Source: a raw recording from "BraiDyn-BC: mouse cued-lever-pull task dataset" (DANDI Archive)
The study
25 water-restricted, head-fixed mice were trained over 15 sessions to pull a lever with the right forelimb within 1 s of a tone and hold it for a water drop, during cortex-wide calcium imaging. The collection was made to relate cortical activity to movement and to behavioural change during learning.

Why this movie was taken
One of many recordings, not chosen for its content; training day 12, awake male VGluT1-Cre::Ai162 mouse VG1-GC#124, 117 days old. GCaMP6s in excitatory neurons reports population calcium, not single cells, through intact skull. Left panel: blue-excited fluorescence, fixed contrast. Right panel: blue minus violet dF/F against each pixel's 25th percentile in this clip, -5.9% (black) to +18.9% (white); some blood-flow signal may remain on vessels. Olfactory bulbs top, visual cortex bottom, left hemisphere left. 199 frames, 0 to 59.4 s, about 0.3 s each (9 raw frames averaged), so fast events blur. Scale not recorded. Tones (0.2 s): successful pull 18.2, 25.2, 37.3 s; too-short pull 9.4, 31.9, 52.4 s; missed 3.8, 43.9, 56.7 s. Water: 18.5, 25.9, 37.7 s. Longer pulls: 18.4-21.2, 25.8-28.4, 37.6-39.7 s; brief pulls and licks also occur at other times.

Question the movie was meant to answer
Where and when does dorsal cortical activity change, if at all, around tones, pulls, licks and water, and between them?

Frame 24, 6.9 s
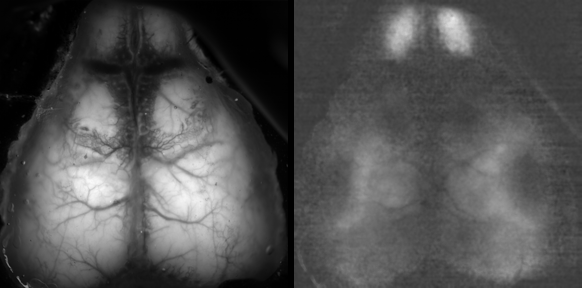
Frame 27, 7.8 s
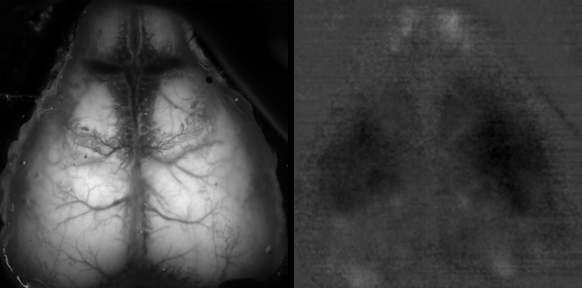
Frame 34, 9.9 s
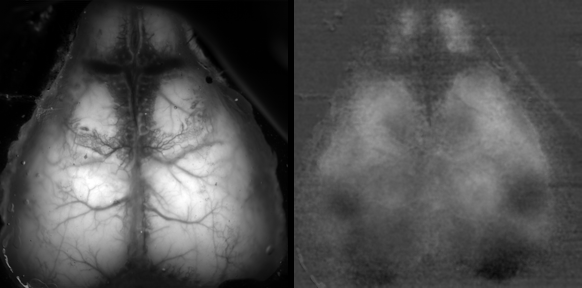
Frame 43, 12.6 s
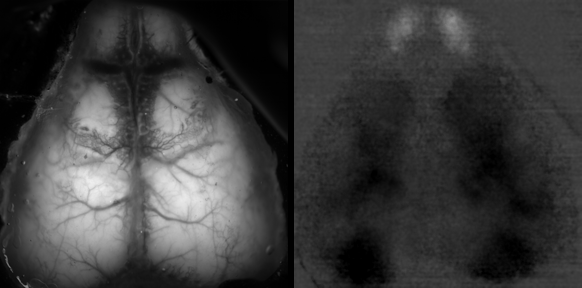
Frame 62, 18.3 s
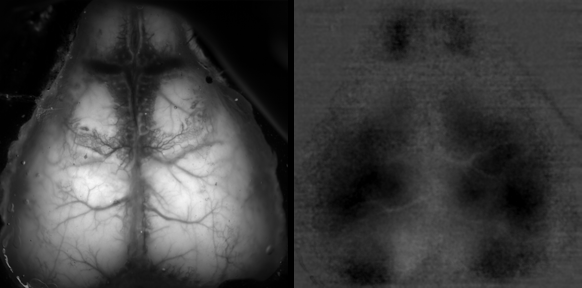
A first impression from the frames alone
The olfactory bulbs switch on in the falling phase of nearly every sensorimotor episode, about 1-2 s before the cortical trough. The notes treat the bulbs as running their own course, but an ordering recurs. The bulbs are strong at 6.9 s before the 7.8-8.4 s trough, around 12.0-12.6 s before the 13.2-13.5 s trough, at 15.0-15.6 s as the self-started episode fades, at 21.9 s before 23.1-23.7 s, at 28.8-29.7 s before the quiet at 30.3 s, at 34.2-34.8 s before 35.4 s, and at 40.5-41.1 s before 42.0-42.3 s. They are at or below reference at or shortly before several onsets (18.3, 32.1, 37.2, 43.8 s). So bulb excitation may mark the end of an action bout: sniffing may restart when pulling and licking stop, or a shared brainstem or neuromodulatory switch may raise the bulb and then quiet sensorimotor cortex. The timing is seen in the frames; the sniffing or switch mechanism is inference. The order breaks down after about 45 s, when bulbs and cortex are active together, and at 25.8 s the bulbs rise briefly with a pull.

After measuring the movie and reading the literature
Smell centres peak as movement-area activity falls
In the first 41 seconds of this recording the mouse's olfactory bulbs peaked about one second after each of seven lever pulls ended, while movement cortex was quieting; in other recordings the bulbs also trail cortex by about half to one second, but are not reliably tied to lever release, and the cause was not measured.

The decisive test of cause, nasal airflow or pupil size alongside the bulbs, could not be run. The test of release locking as a general rule was run and mostly failed: bulb peaks cluster 0.75-1.45 s after release above chance in 1 of 4 other movies with pulls. The test of the bulbs as a predictor of cortical quieting also failed, in 0 of 5 movies.

What is seen is still clear. Between 5 and 42 s, all seven bulb peaks come while sensorimotor activity falls and before its trough, by 0.9-1.8 s in six of them. Bulb activity follows cortex by 1.2 s. Both bulbs agree, blue light alone shows the same peaks, and the image hardly moves. Averaging and background subtraction cannot create a one-second lag, although 0.3 s frames limit its precision.

In the seven pulls, which last from 0.1 to 2.8 s, the bulb peak follows lever release by 1.0-1.2 s, whereas it follows pull onset by 1.1-3.8 s. This held for rewarded and unrewarded pulls. The regularity belongs to that window. Over the whole clip 6 of 10 pulls fit, and cortex delayed by 1.2 s then describes the bulbs better than release does (32% against 24% of variance).

The other movies support the lag more than the release. The bulbs trail cortex by 0.6-0.9 s in 4 of 4 and rise across bout ends in 3 of 4, but delayed cortex always fits better than release. Bulb and cortex move in opposite directions across only 18 of 53 releases. In a still mouse 12 of 12 bulb peaks occurred without pulls or licks. In two of these movies blood flow or display damping is not excluded.

The likely cause, inferred, is sniffing or slow arousal that outlasts movement. Bulb output follows sniffing even without odour, and the source paper states that its bulb trace matches pupil dilation. A switch that raises the bulbs and quiets cortex has no support beyond the order of events. Low bulb activity before cues partly reflects a task that withholds the tone until the mouse stops pulling; it was in its lowest tenth before 4 of 9 pulls.

The nearest known result is the source paper itself, which aligns the bulb to pull onset; its figure was unavailable. What remains new is modest: a measured lag in a few one-minute clips from three pulling mice, and a neat post-release peak in seven pulls of one mouse. The dataset's pupil and nose videos, aligned to release across sessions, would settle it.

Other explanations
1. Bulbs, or a shared switch, quiet the cortex. For: bulb peak precedes the trough in 7 of 7. Against: bulbs add no prediction of cortex in 0 of 5 movies reaching significance (here R2 0.26 to 0.26, p = 0.68); a trough ends any decaying bout. A common switch is not excluded. Likelihood 6%.
2. A fixed delayed copy of cortical or movement activity, with nothing special about release. For: beats release in 5 of 5 movies over whole clips. Against: in 4-44 s here release explains twice the variance. This describes timing and is compatible with sniffing or arousal as cause; as the description, likelihood 60% across movies and 30% for 5-41 s here.
3. Release-specific signal. For: 7 of 7 here. Against: selected window; above chance in only 1 of 4 other movies. Likelihood 12%.
4. Blood flow or motion. Against: checks. In VG1-GC#52 and at rest inferred violet follows the bulbs (r = 0.96, 0.93), so blood flow or damping is not excluded there. Likelihood 4% here.
5. Task schedule: the next cue comes 3-4 s after a trial and is postponed by pulling, so low bulbs before cues partly reflect enforced stillness.
6. Water or taste: the peak also follows unrewarded pulls (4 of the 7). Likelihood 3%.

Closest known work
PMC12307678 (opened, partly read), the nearest: same dataset; OB time course said to match pupil dilation in one example session, aligned to pull onset. Left as new: the measured bulb-behind-cortex lag and the post-release peak in seven pulls.
PMC3610170 (opened, passages): awake mitral/tufted population calcium predicted by sniff timing; odours, no motor task.
PMC7378796 (opened, passages): sniff-locking without odour in receptor and output neurons; no action bouts.
PMC8007577 (opened, passages): breathing and bulb drive differ by behavioural state in rats; LFP.
PMC3398873, PMC3027679, PMC5088187 (abstracts only): nasal flow effects on bulb odour responses; pupil in a Go/NoGo task.

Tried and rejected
Bulbs as predictor of the cortical trough: 0 of 5 movies. Release locking as a general rule: 1 of 4 other movies above chance, and delayed cortex fits better in 5 of 5 whole clips. Onset and lick-end alignment: more scatter than release in the seven pulls. All bouts pooled: peak 0.55 ± 0.71 s after bout end.
Processing: 0.3 s averaging limits timing precision but cannot make a 1 s lag; the 25th-percentile baseline scales each pixel and does not move peaks; violet subtraction is not the source, as blue alone peaks at the same frame in 6 of 7 pulls and one frame earlier in the other. The one-minute excerpt could overstate regularity, and the excerpt's second part does weaken it.
Not possible here: airflow, pupil, full-rate traces, true violet traces, other sessions. Ten searches found no direct match.

